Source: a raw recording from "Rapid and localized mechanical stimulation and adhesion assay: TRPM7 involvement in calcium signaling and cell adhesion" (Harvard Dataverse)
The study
The authors vibrate the gel beside human umbilical vein endothelial cells (HUVECs) with a glass probe and measure intracellular calcium. One series compares gel coatings (full, low or no fibronectin); another compares TRPM7 siRNA with non-targeting siRNA.

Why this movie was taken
It is one recording of many in the coating series, made to compare calcium across coatings. The 20 kPa polyacrylamide gel had no crosslinker or fibronectin; no siRNA (from the file name); 37 °C. Left: DIC. Right: same field, YPet/ECFP ratio of the Cameleon calcium sensor, higher meaning more calcium; log colours: blue ≤1.5, cyan 2.0, green 2.7, yellow 3.7, red ≥5. Brightness follows sensor fluorescence; colour in dim areas is unreliable. 40x widefield; pixel size not recorded (about 0.4 µm, inferred). The 20 frames are unevenly spaced over 0-462 s: every 30 s to 150 s, then from 233 s about 4-9 s apart, then every 30 s from 282 s. The stimulus is logged in the gap between frames 6 and 7. By the paper's method, the probe was set 6 µm from the cell edge, vibrated at about 207 Hz and lifted; this is not filmed and its position is not logged. No bleach or drift correction.

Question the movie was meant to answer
Does the calcium ratio in a cell on uncoated gel change after probe vibration and, if so, when, where and by how much?

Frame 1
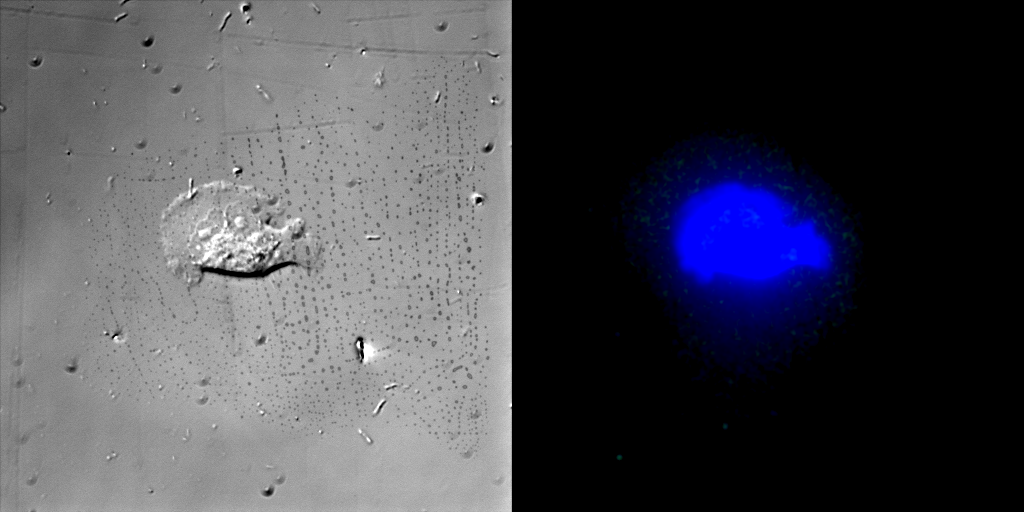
A single endothelial cell sits without neighbours on a soft gel, so any calcium response will have to come from the cell itself rather than through junctions with others. Endothelial cells normally keep cytosolic calcium near 100 nM, against millimolar levels outside, by pumping it out and into the ER. Force on adhesions or membrane can open channels, with TRPM7 the candidate in this study, and ER release can amplify that entry. In Cameleon, calcium-bound calmodulin folds onto its partner peptide, bringing ECFP and YPet together and raising the ratio. The experiment asks whether vibration carried by the gel still triggers this when no fibronectin was coupled for integrins to grip.

The cell is at rest: nearly its whole body reads at or below 1.5, with only a few faint patches slightly higher, and there is no hot spot or wave. Changes below 1.5 would be hidden by the scale, and the speckled halo beyond the cell is dim background. The cell has nonetheless attached and partly spread, with a thin rounded lamella on one side, a thick granular centre, and a smooth opposite edge slung between two corners, probably under actomyosin tension. It may be holding on through serum proteins or matrix it secreted.

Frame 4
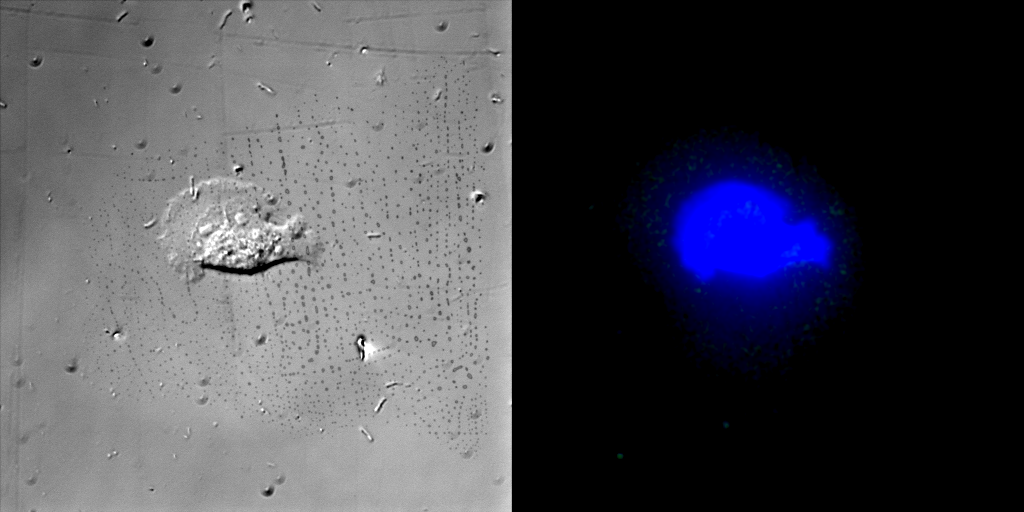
The cell stays at calcium rest through the first 90 s on the recording schedule, its pumps still balancing whatever calcium leaks in. Almost the whole body remains at or below 1.5, with the same faint patches in the lamella and the narrow end and no rise spreading from any of them. Those persistent patches are more likely local differences in sensor signal or cell thickness than calcium events.

At 30 s a thin rim of about 1.7 follows the taut edge. It could be mistaken for stretch-gated entry there, but it is almost gone by 60 s, with only a trace near one corner at 90 s, and never spreads inward. A slight offset between the YPet and ECFP images at this sharp border is the likelier cause: in another uncoated cell of this series, such a rim came with a dip on the opposite side, as an offset predicts. A brief submembrane rise cannot be excluded.

The cell is already creeping while its calcium stays flat. The lamella's front advances and the taut edge draws in, each by about 1 µm, while the gel beneath stays still. This slow shift probably reflects actin-driven protrusion at one side and actomyosin tension at the other. A real response to the probe should exceed the rim and reach the cell interior.

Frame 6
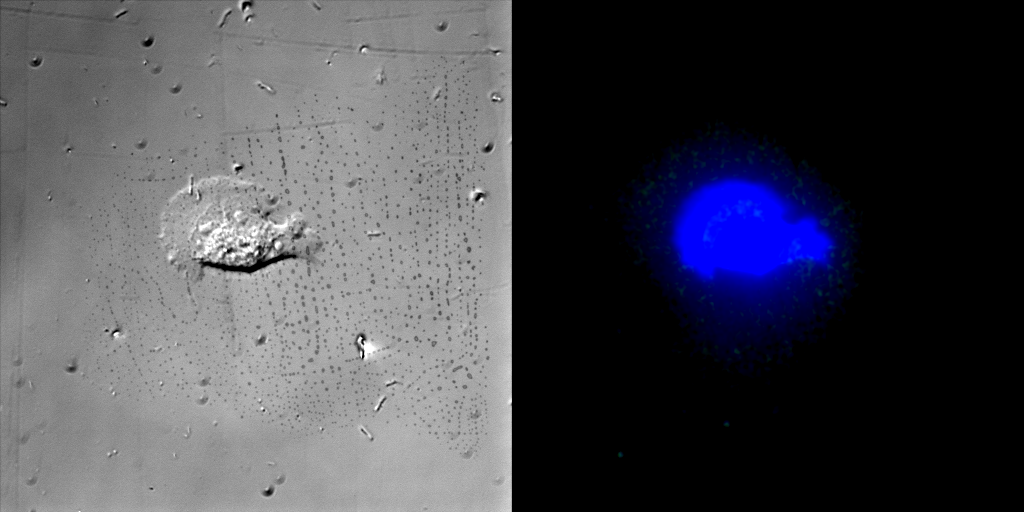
The cell is still at calcium rest at 150 s, the last frame before the probe, with most of its body at or below 1.5 and no wave crossing it. The faint patches have joined into a fuller arc where the thin lamella meets the granular centre, and those in the narrow end are slightly more distinct. They reach about 1.6 at most and do not spread, so this may be sensor noise or a change in cell thickness or focus. A small local calcium rise, perhaps from ER in that zone, cannot be ruled out, but they set a slightly uneven baseline for judging the response.

The cell's margin is less static than its calcium. Between 120 and 150 s the whole taut edge draws inward by roughly 1.5 µm, as much as in the previous two minutes, and the lamella's front edges forward. The cell is probably pulling up its rear by actomyosin contraction as some attachments give way, before any probe has touched the gel. The thin skirts at the two corners still rest on the gel. A fine strand beyond the lamella-side skirt is detached from it and resembles the small rod that has been drifting past the cell, so it is weak evidence for a retraction fibre.

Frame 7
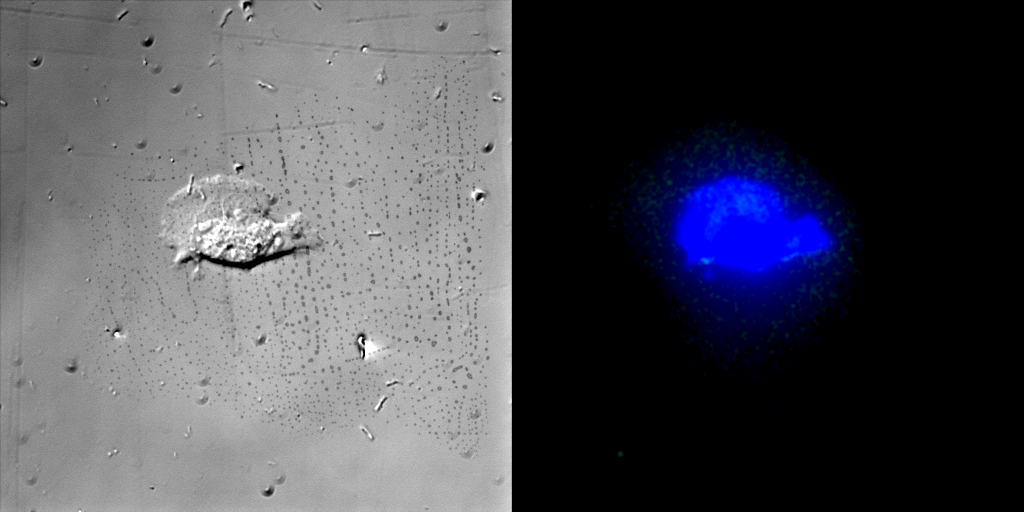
In the first frame after the probe, at 233 s, the cell shows at most a weak calcium elevation. The arc of patches has widened into a faint mesh across much of the lamella, peaking near 1.65, while the granular centre stays at or below 1.5. This exceeds anything in the lamella at baseline. Modest entry through channels in the lamella could produce it, but so could a thickness change or baseline drift, since the dim halo beyond the cell has also risen. A brief peak could have been missed in the 83 s gap, although the method resumes imaging soon after the vibration.

The margin has changed more clearly. The taut edge has shifted inward by a further 1.5 µm or so, and the thin skirt below the narrow end has withdrawn. The skirt at the lamella-side corner has drawn into a compact fold, leaving a small foot on the gel that a thin tether still joins to the cell. Contraction against uneven adhesions probably did this, with the foot holding where the surrounding membrane let go. Small spots of about 1.7 near the fold and along the edge by the narrow end fit image offset at the border; the cell creeps too slowly for its own motion to cause them, and local entry remains possible.

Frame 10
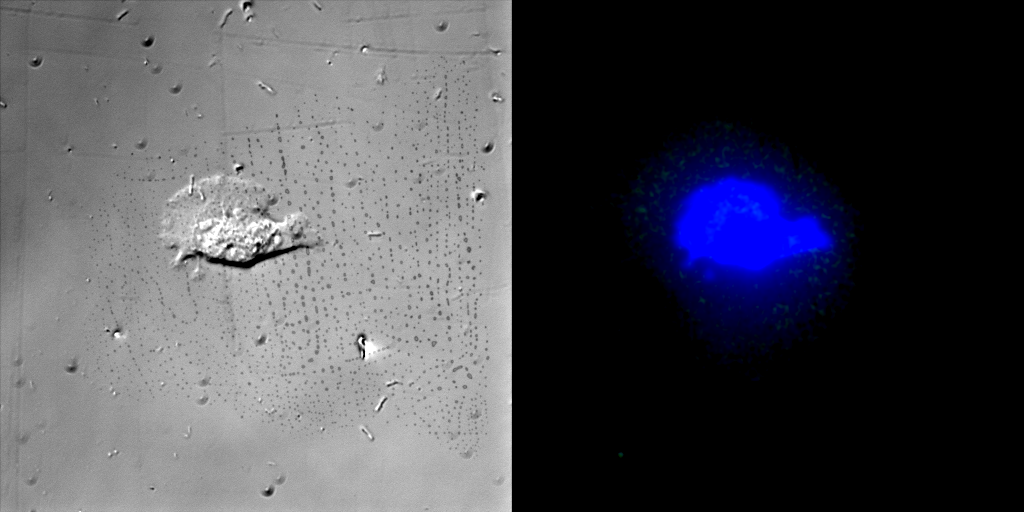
The cell settles back toward calcium rest, with no delayed wave after the probe. These frames run from 238 to 252 s, about 5 to 19 s after the first post-probe frame. The faint mesh across the lamella fades mostly within the first 5 s, then thins to a broken arc beside the granular centre, much like the pre-probe pattern. The patch in the narrow end persists.

A small calcium rise being cleared by plasma-membrane and ER pumps could fade this fast. However, the dim halo falls too, more slowly, so a shift in background or focus explains it about as well. Either way, the change stays near or below 1.6 and the granular centre never leaves the resting range.

The spots along the taut edge fade, return and fade again without spreading inward, which makes local entry there less likely than image offset. The taut edge itself moves by less than 1 µm here, but the compact fold at its lamella-side corner draws in by up to about 2 µm, and the tether to the foot left on the gel lengthens. The rear is therefore still pulling in, through its weakest corner, while the remaining attachments bear the load.

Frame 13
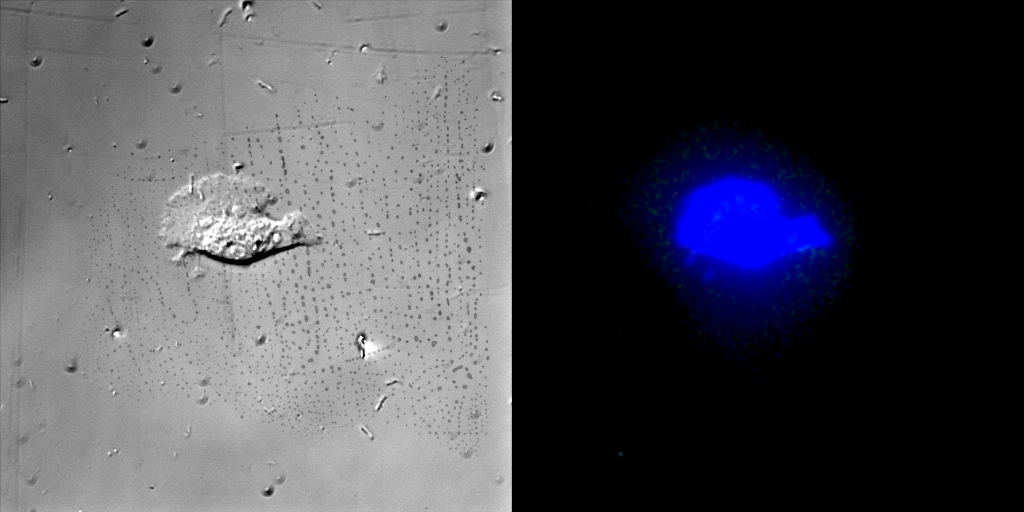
The cell stays at calcium rest from 260 to 276 s, about 27 to 43 s after the first post-probe frame, with no delayed wave or second rise. The granular centre remains at or below 1.5, and the broken arc beside it flickers and ends slightly fainter, no stronger than before the probe. Either its pumps hold cytosolic calcium down, or any change lies below the scale's floor.

At 260 s a thin rim of about 1.7 lights most of the taut edge and its lamella-side corner, then largely fades by the next frame, leaving traces near both ends. Stretch-gated entry under the membrane could look like this. However, it follows the border without reaching inward and matches the rim at 30 s, before any probe, so a brief offset between the YPet and ECFP images is likelier.

The rear keeps withdrawing. Between 252 and 276 s the taut edge moves inward by another 1 to 1.5 µm along most of its length, and the fold at its lamella-side corner shortens, while the tethered foot stays where it was on the gel. Actomyosin contraction with gradual loss of attachments probably drives this. It proceeds without a visible whole-cell calcium rise, and the same retraction had begun before the probe.

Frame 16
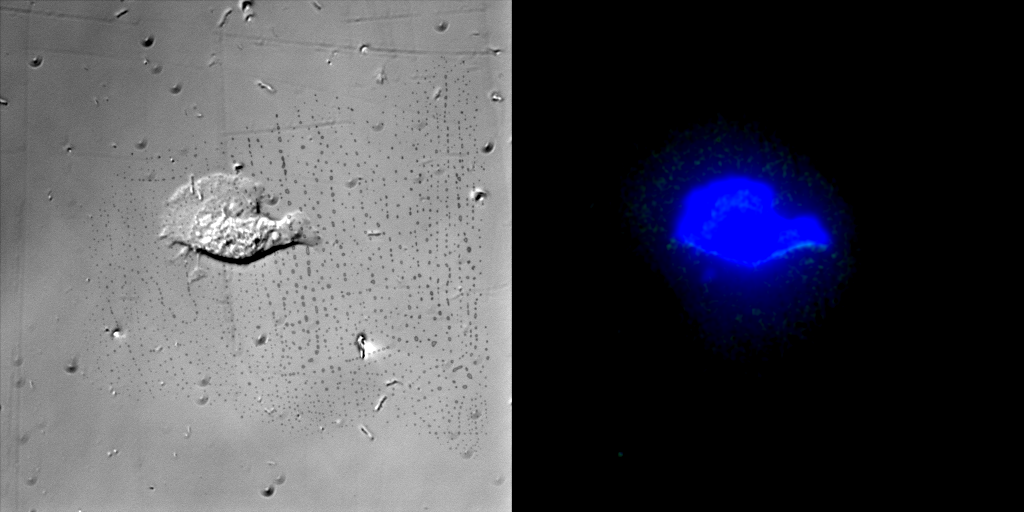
The cell may be raising calcium slightly, but only in its thin regions and slowly, while the granular centre stays at or below 1.5. This interval runs from 282 to 342 s, ending about 110 s after the first post-probe frame, so it is too late and gradual to look like a prompt, probe-triggered wave.

The rim no longer flickers as it did before. It lengthens step by step from the narrow end along the taut edge, reaching about 1.7 and finally the lamella-side corner. The arc beside the centre strengthens with it, though to less than half the rise seen at 233 s, and so does the patch in the narrow end. Slow entry through channels under a tensed membrane could do this, but a growing offset between the YPet and ECFP images, or a thickness change, fits the border-limited rim as well.

The cell is also reshaping. The notch between lamella and narrow end widens, probably as cortical contraction pulls that side of the lamella back. The fold at the lamella-side corner thins and lets go of the gel, so the taut edge now runs to a new anchor farther up the lamella. The edge itself draws in by less than 1 µm, so the rear's retraction is slowing.

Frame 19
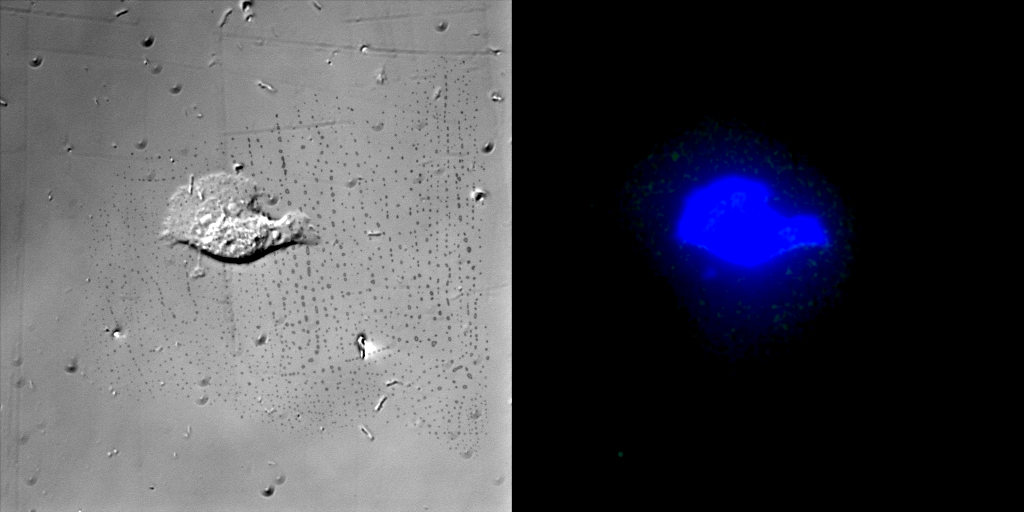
The cell drifts back toward its earlier calcium rest, so the slight rise at its thin margins was not the start of a larger response. This interval runs from 372 to 432 s. The rim along the taut edge first weakens and breaks up, then survives mainly beside the narrow end as a thin trace of about 1.6. The arc in the lamella outlasts most of the rim and dims clearly only in the last frame, while the narrow-end patch persists and the granular centre never leaves the resting range.

Pumps clearing a small submembrane entry could produce this decline, but changing image registration, focus or cell thickness fits a border-limited signal better. The possible slow rise up to 342 s therefore looks less convincing.

The notch between lamella and narrow end keeps widening, mainly because the lamella's margin beside it draws back by about 1 µm, probably through local cortical contraction. The taut edge has almost stopped moving, and the fold at its lamella-side corner is gone, leaving the foot on the gel still joined by a thin tether. The rear has probably reached a new balance between tension and its remaining attachments, again without a visible whole-cell calcium rise.

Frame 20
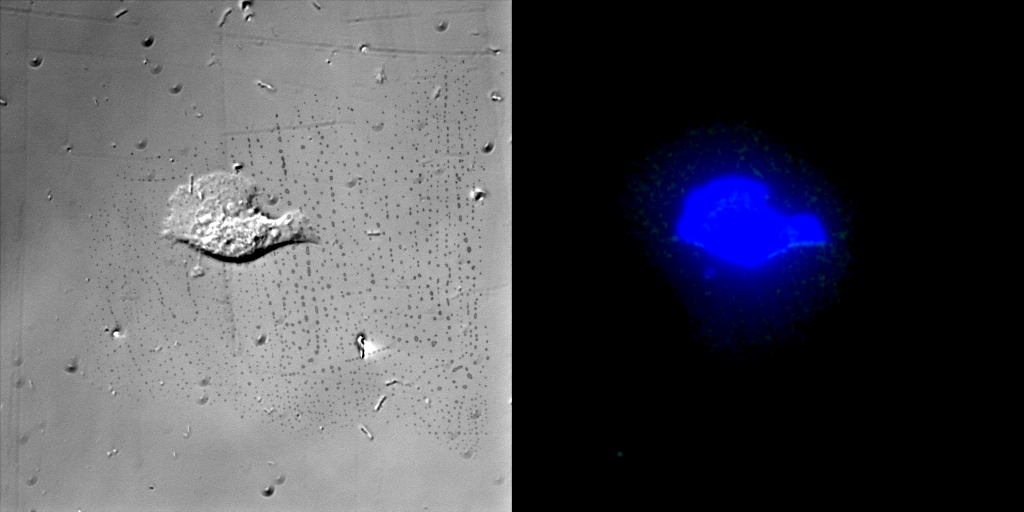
The cell ends the recording at calcium rest. Over these last 30 s, to 462 s, the rim strengthens a little along the taut edge beside the narrow end, to nearly 1.7, and the arc in the lamella barely changes, while the granular centre stays at or below 1.5. This rebound makes the preceding decline look like part of an ongoing fluctuation rather than pumps clearing an entry.

The narrow end's outer margin now slopes to a finer point, probably because weakly held membrane is drawing in while the tip stays anchored; a focus change could contribute. The taut edge has stopped retreating.

For the question asked, this cell shows no clear calcium response from 233 s onward, only a faint, brief lamella signal and margin changes like those at baseline. In two cells of this series on full fibronectin, calcium was plainly raised in the first frames after the probe and for tens of seconds more, so a similar response should have been caught here. A brief peak in the 83 s gap, or a rise below 1.5, could still be missed. Poor force transfer without fibronectin-bound integrins could explain the difference, but one cell, with no later stimulus to prove its sensor responsive, cannot test that or TRPM7's role.

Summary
An endothelial cell keeps cytosolic calcium low by pumping it out and into the ER, while force on adhesions or membrane can open channels. This lone cell stayed near calcium rest throughout, with most of its body at or below 1.5. (Times are scheduled, with frame labels in brackets where they differ.) In the first frame after the probe, at 233 s (label 146 s), the lamella showed a faint mesh peaking near 1.65 that faded mostly within 5 s and was back near its earlier pattern by 252 s (219 s). A rim of about 1.7 came and went along the taut edge both before and after the probe.

The cell's shape changed more. The lamella's front advanced about 3 µm, mostly by 233 s, passing a rod of debris that stayed in place. The taut edge at the rear withdrew about 6 to 8 µm, slowly at first, faster from 120 to 150 s (97 to 122 s), and again from about 252 to 282 s (219 to 316 s), then nearly stopped. The gel did not drift. This looks like slow polarised movement, probably actin-driven protrusion in front and myosin contraction behind. It began before the probe. (Distances use the inferred pixel size.)

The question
The movie answers this partly. From 233 s (label 146 s) to 462 s the cell shows no clear, sustained calcium response: the granular centre never leaves the resting range and no wave crosses it. The only candidate, the lamella mesh at 233 s, exceeds every baseline frame, but the displayed lamella average rises only about 3%, and the dim halo around the cell rose with it. Related work by this method counts changes within 10% as no response (PMC3203865). The edge rim matches the one at 30 s (24 s), before the probe. In another uncoated recording such a rim was paired with a dip on the opposite side, so image offset is likelier than calcium entry.

Other recordings show what a response looks like. Two cells on full fibronectin rose strongly, one across most of its body to 5 or more, and one on low fibronectin rose locally to nearly 3; all were still raised tens of seconds after the first post-probe frame. Two other uncoated cells showed no clear rise. A brief peak in the 83 s gap, or any change below 1.5, would be missed. With so few cells, and no proof that this one's sensor was responsive, this cannot show that missing fibronectin prevented a response.

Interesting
1. The cell moves on gel given no fibronectin, so it may grip adsorbed serum proteins or its own matrix. Movement is certain; the adhesion source is a guess. Stain for fibronectin and active integrins, or block integrins in serum-free medium.

2. As the taut edge withdrew, the cell left a small foot on the gel where its corner skirt had been. It stands out from 233 s (label 146 s) to the end, with dim sensor signal at its place, and a thin tether joins it to the cell throughout. Some attachments may have held more firmly than the membrane behind them. I am fairly sure it is cell material. Test with a membrane dye, higher magnification and traction-force imaging.

3. The notch between lamella and narrow end widened steadily from about 120 s (97 s), roughly doubling by the end, and the narrow end later tapered. Local cortical contraction could be separating a tail from the lamella; confidence in the widening is moderate, in the cause low. Image F-actin and myosin live with and without blebbistatin, including unstimulated cells, since remodelling began before the probe.

